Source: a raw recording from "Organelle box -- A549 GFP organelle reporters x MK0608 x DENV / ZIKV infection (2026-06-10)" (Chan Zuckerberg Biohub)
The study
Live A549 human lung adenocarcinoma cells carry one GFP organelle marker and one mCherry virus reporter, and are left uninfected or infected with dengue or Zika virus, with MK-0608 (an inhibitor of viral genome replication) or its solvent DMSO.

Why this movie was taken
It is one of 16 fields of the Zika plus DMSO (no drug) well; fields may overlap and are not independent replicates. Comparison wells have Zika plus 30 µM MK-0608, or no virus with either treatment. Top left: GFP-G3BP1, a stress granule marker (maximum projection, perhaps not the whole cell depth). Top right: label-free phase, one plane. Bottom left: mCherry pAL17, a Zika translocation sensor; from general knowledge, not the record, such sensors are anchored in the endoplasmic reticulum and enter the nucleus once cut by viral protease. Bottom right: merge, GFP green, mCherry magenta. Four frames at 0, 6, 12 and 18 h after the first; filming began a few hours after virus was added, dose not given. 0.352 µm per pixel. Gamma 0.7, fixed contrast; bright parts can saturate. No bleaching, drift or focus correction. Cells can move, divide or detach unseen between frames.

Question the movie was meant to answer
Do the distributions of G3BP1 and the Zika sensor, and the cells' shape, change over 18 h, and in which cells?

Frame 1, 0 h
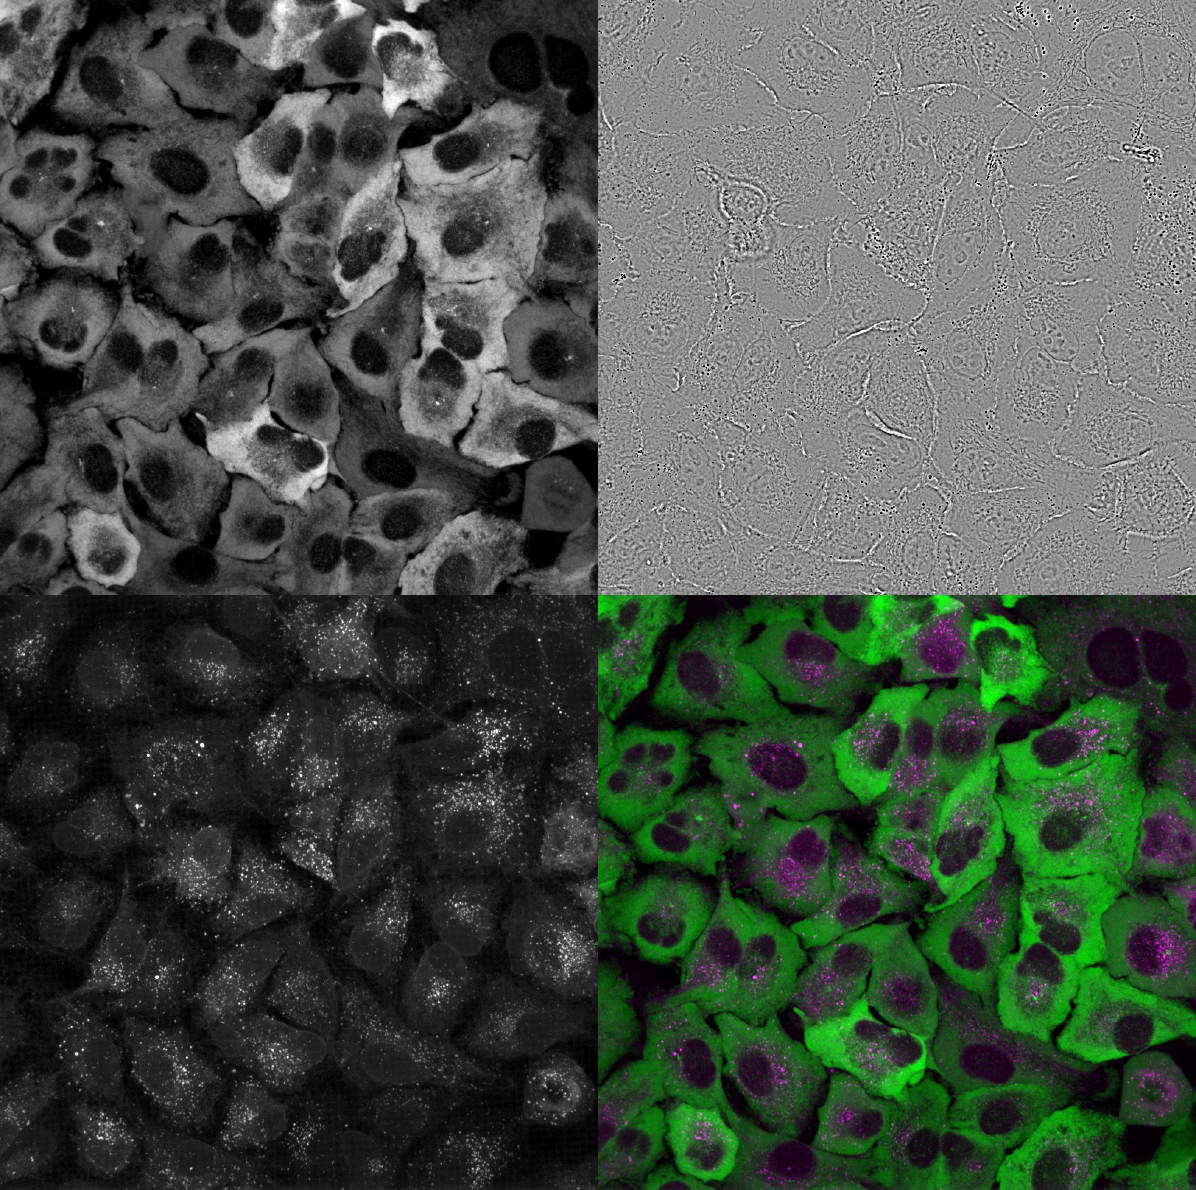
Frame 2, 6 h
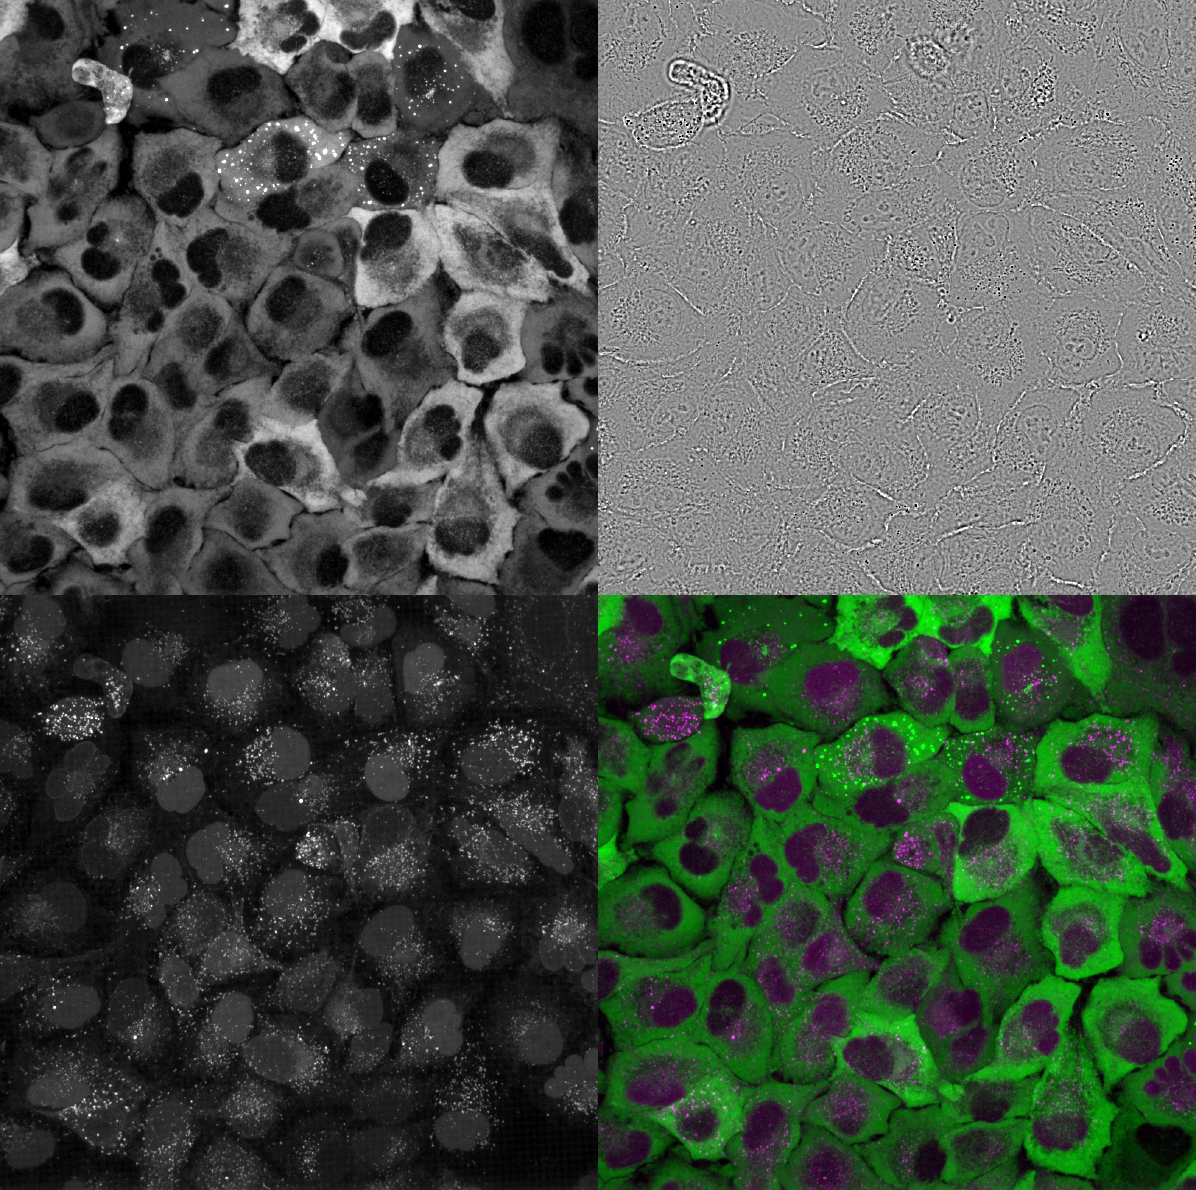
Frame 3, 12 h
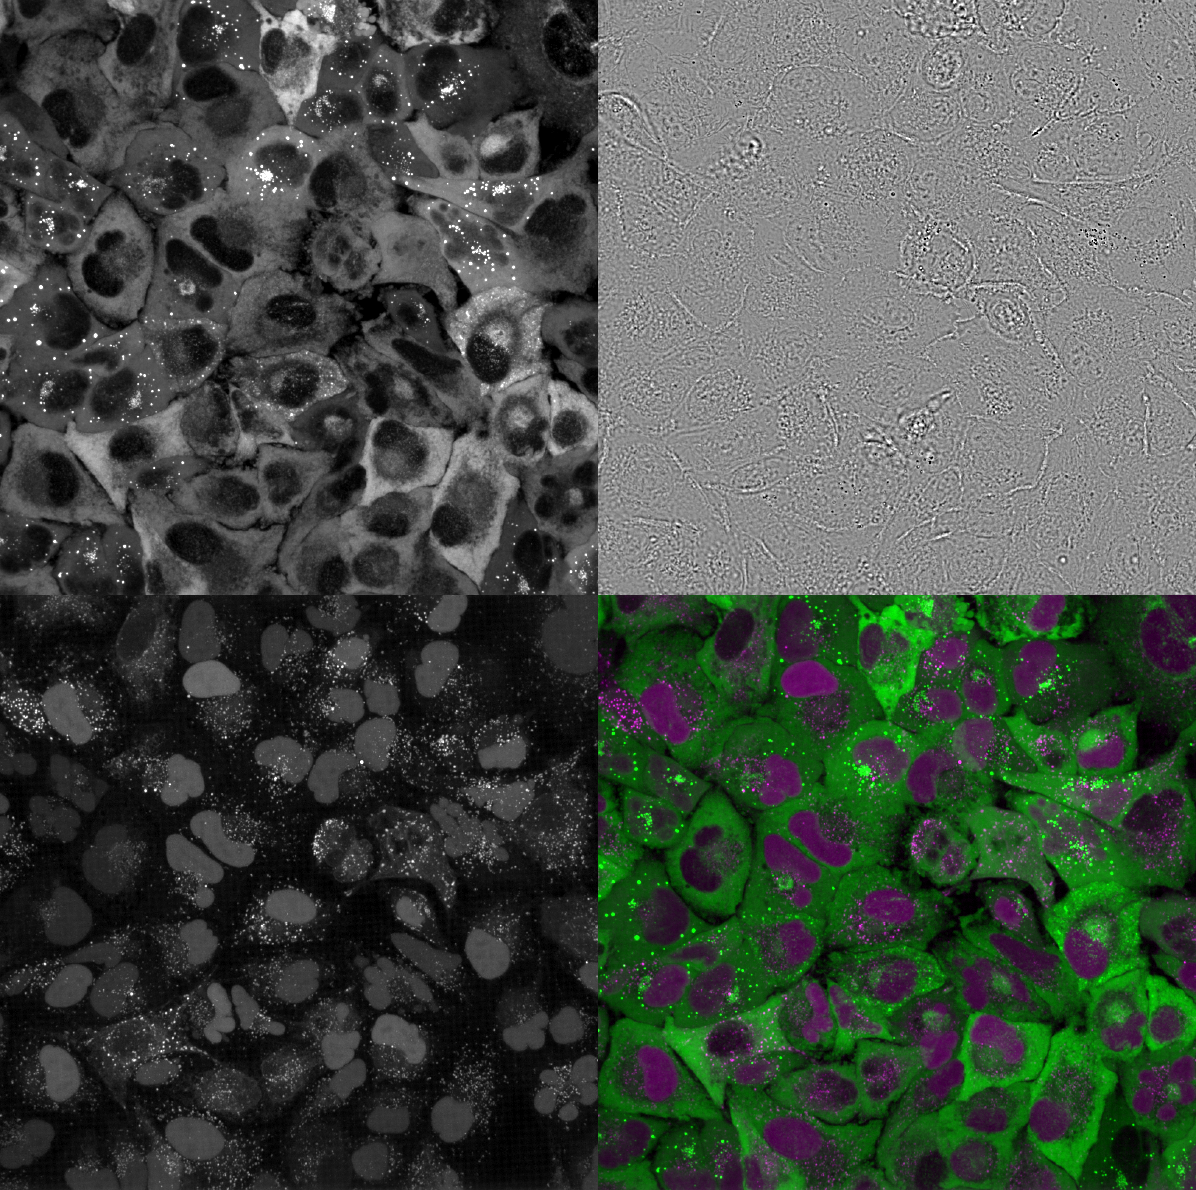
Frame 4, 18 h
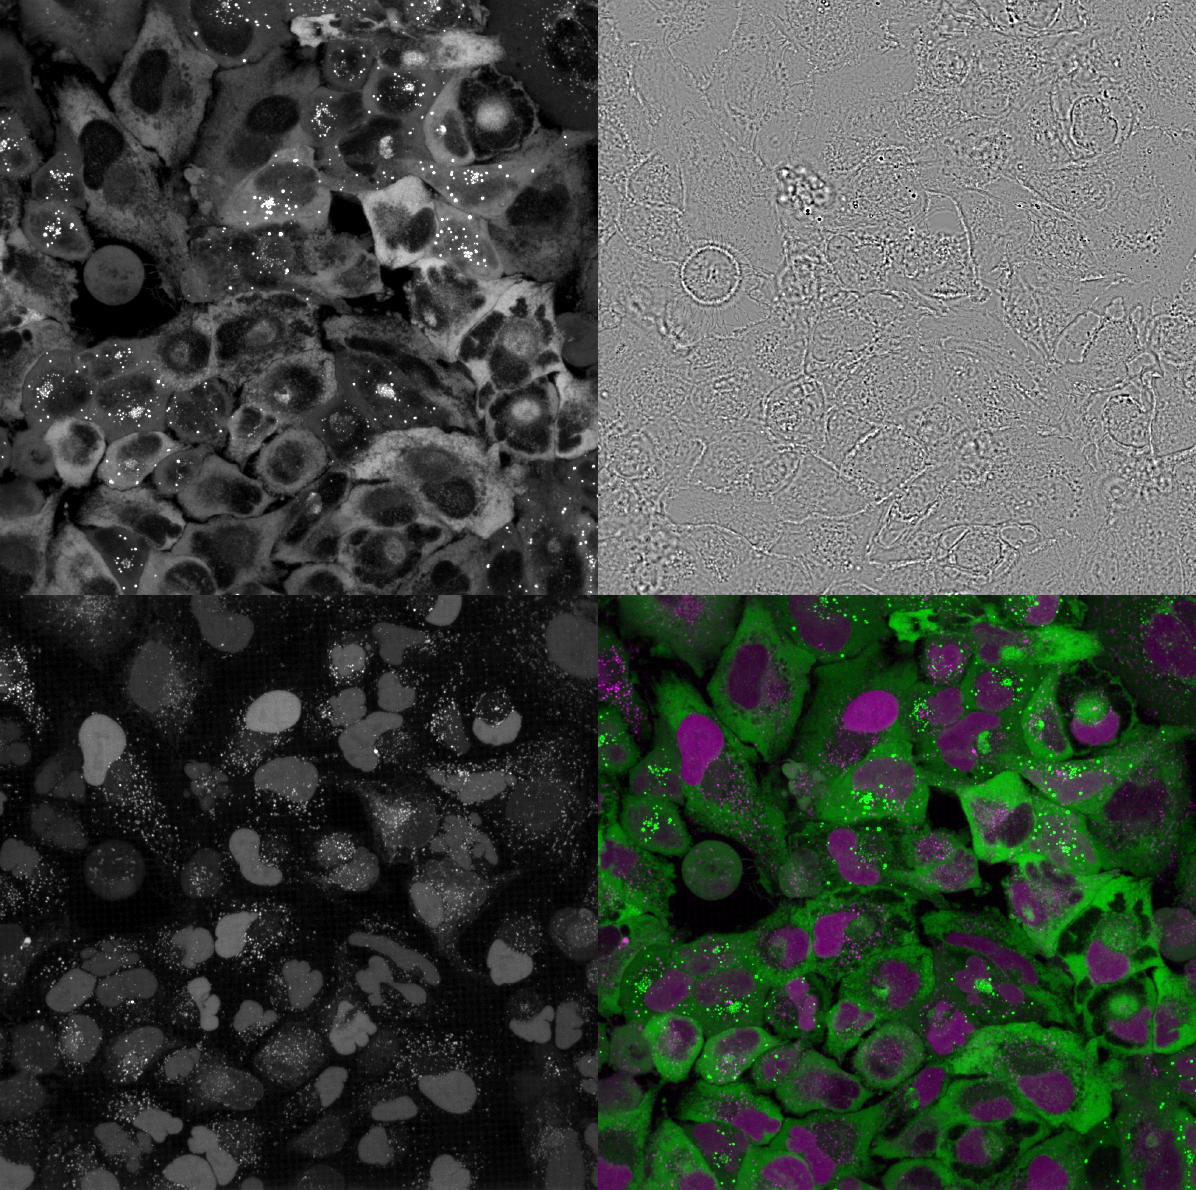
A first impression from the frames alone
G3BP1 gathers as a core or ring inside a compartment that earlier excluded it. Frames: at 6 h many cells have a G3BP1-poor zone beside the nucleus. At 12 and 18 h several such zones hold a rounded patch, or a small ring with a dark centre, and one nucleus at upper right becomes a crescent around a core. The contrast thus reverses within the centre of the zone. Knowledge: flaviviruses concentrate ER at replication sites, and G3BP1 binds RNA. Inference: the core may be G3BP1 drawn to viral RNA, cytosol walled in by ER, or a region around the centrosome from which ER is displaced. The nested order of nucleus, poor zone and rich core is a structure a simple exclusion model does not predict.

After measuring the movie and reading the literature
G3BP1 cores inside likely Zika replication zones
In three fields of one well of Zika-infected lung cells, the protein G3BP1 is thinned out of a zone beside the nucleus and a bright core or ring of it later shows at the zone's centre, which fits the known hollow doughnut shape of the virus's replication compartment.

Zika virus rebuilds the endoplasmic reticulum into a compact replication compartment beside the nucleus. No label in this movie marks that compartment, no z-slices exist and no free-GFP control was filmed, so the cause of what follows is untested.

What is seen: at 6 h many cells have a G3BP1-poor zone touching the nucleus, and at 12 and 18 h several zones hold a bright patch or small ring, often beside a notched or crescent nucleus. In four cells chosen for clear cores, 4 of 4 show a core within a darker surround at 12 h, and 3 of 4 show a clear poor zone beforehand in profile. Cores occur in 3 of 3 Zika+DMSO fields, all of one well, and by eye in 0 of 3 comparison fields. Isolated domes at 18 h number 33, 25 and 21 against 10, 13 and 10. This counter also collects slivers of cytoplasm, and a second measure, ring closure, did not separate conditions (24 of 60 uninfected sites passed).

The anatomy is most likely known. Zika's viroplasm is a doughnut beside a bean-shaped nucleus, with the centrosome and microtubules in a hollow core, maturing between 12 and 24 h (PMC8699624). I infer that the poor zone is this doughnut and the bright patch its centre. The nested order that seemed to defy an exclusion model follows from a hollow compartment. What is left as new is seeing it live through G3BP1.

Enrichment above cytosol is not established. Cell D in field C6_14 is the only one of four above both comparisons: a crescent peaking at 0.77 where nearby cytoplasm is about 0.1 and had been 0.21-0.30 at 6 h. Cell B is 1.4 times its outer cytoplasm at 12 h but hardly above its own 6 h level. Cell A exceeds its 6 h level 1.6-fold. Core C at 18 h and core D at 12 h are no brighter than cytoplasm. Whole-field GFP also dims more in these fields than in uninfected cells, which can raise ratios without any gathering.

The maximum projection could exaggerate a core by adding bright cytoplasm from another depth; it explains the dark ring and notched nucleus less easily. Resizing and gamma are unlikely causes, since comparison fields were treated alike. Trapped cytosol, RNA binding, merged granules and crowding in swollen cells all remain open. The record reports no such result. SEC61B fields from the same archive, single z-slices, free GFP and dsRNA staining would decide.

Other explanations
1. Plain cytosol left or trapped in the hollow centre, no binding (about 45% as the sole cause). For: C, D at 12 h and B against its own 6 h level need no enrichment. In the field as a whole the median GFP grey falls more in Zika+DMSO (69 to 53, 81 to 63, 81 to 66) than in uninfected DMSO (76 to 70), so a core/periphery ratio may rise because the periphery dims. Against: D at 18 h, A at 12 h.

2. G3BP1 bound to viral RNA (about 25% as a contributor). For: published G3BP1-dsRNA colocalisation in Zika-infected Huh7 cells; dsRNA lies close to the viroplasm core. Against: the dsRNA subcompartment belongs to the zone, most of which is G3BP1-poor. No RNA label.

3. Stress granules fused or clustered at the centre (about 20%). For: granule cells have juxtanuclear clusters; the ring at (187,287) and cell C at 12 h are in cells with puncta; D's crescent could be merged granules. Against: most cores are smooth.

4. Maximum projection of thicker cytoplasm, or crowding in vacuolated, rounding cells (about 15% as the main cause, more as a contributor to brightness). For: no z-slices; A and B are full of dark swollen areas at 18 h. Against: cores in B and C come before those areas at 12 h and lie beside, not over, the mCherry-filled nucleus.

5. Display or saturation (under 2%): same contrast in all movies; no saturated pixel in core D.

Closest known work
Nearest: PMC8699624 (opened). Zika forms a toroidal ER-derived viroplasm beside a bean-shaped nucleus, 23% of infected cells at 12 h and 79% at 24 h; centrosome, microtubule cluster and sometimes Golgi in the core; dsRNA close to the core. Same: shape, place, timing, nucleus. Differs: fixed SNB19 cells; passages read do not mention G3BP1. Left as new: G3BP1 seen live as the poor zone and the core of such a structure, in A549 cells.

PMC13517270 (opened): same group; toroid with hollow core, NS3 drives a similar structure; consistent toroids with the MR766 strain only (the strain in this movie is not given). No G3BP1 passage returned.

PMC6613768 (opened): G3BP1 colocalises with dsRNA and E protein in Zika-infected Huh7 cells and is in isolated replication complexes. Differs: fixed cells; no poor zone with rich core in passages read. Its strong dsRNA colocalisation does not obviously fit a G3BP1-poor replication zone.

PMC10754076 (opened): ER concentrates into perinuclear main replication compartments, live HeLa cells; reports formation independent of microtubules and actin. No G3BP1 passage returned.

PMC10830107 (opened): G3BP1 excluded from the SARS-CoV-2 replication organelle; 10% of Zika-infected A549 cells have granules at 24 h. No core described in passages read.

PMC9640912 (opened): live perinuclear ER increase in dengue infection; no G3BP1.

PMC8435300 (abstract only): viral factories in Zika-infected glioblastoma cells by electron tomography.

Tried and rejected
Measurements that failed or went against the reading: a closed-ring blob detector fired in every condition and was dropped, though its strictest count rose in the main field (26 to 84). Control profiles gave many false closed rings (24 of 60 in uninfected DMSO). Its core/periphery column is unreliable in crowded or vacuolated cells; it gave 0.67 in one core and 1.05-1.11 in three. Dome counts start as high in uninfected DMSO (14) and D6_9 (16) as in the main field (13). Core C at 18 h and core D at 12 h are not brighter than cytoplasm; B barely exceeds its own 6 h level. A check returned no output. Saturation and display scaling were checked and rejected. Not possible or not done: z-slices, free GFP, other labels, blind scoring, sensor measurement in comparison fields. No further analysis was run after the review of this report because at most one call was left.

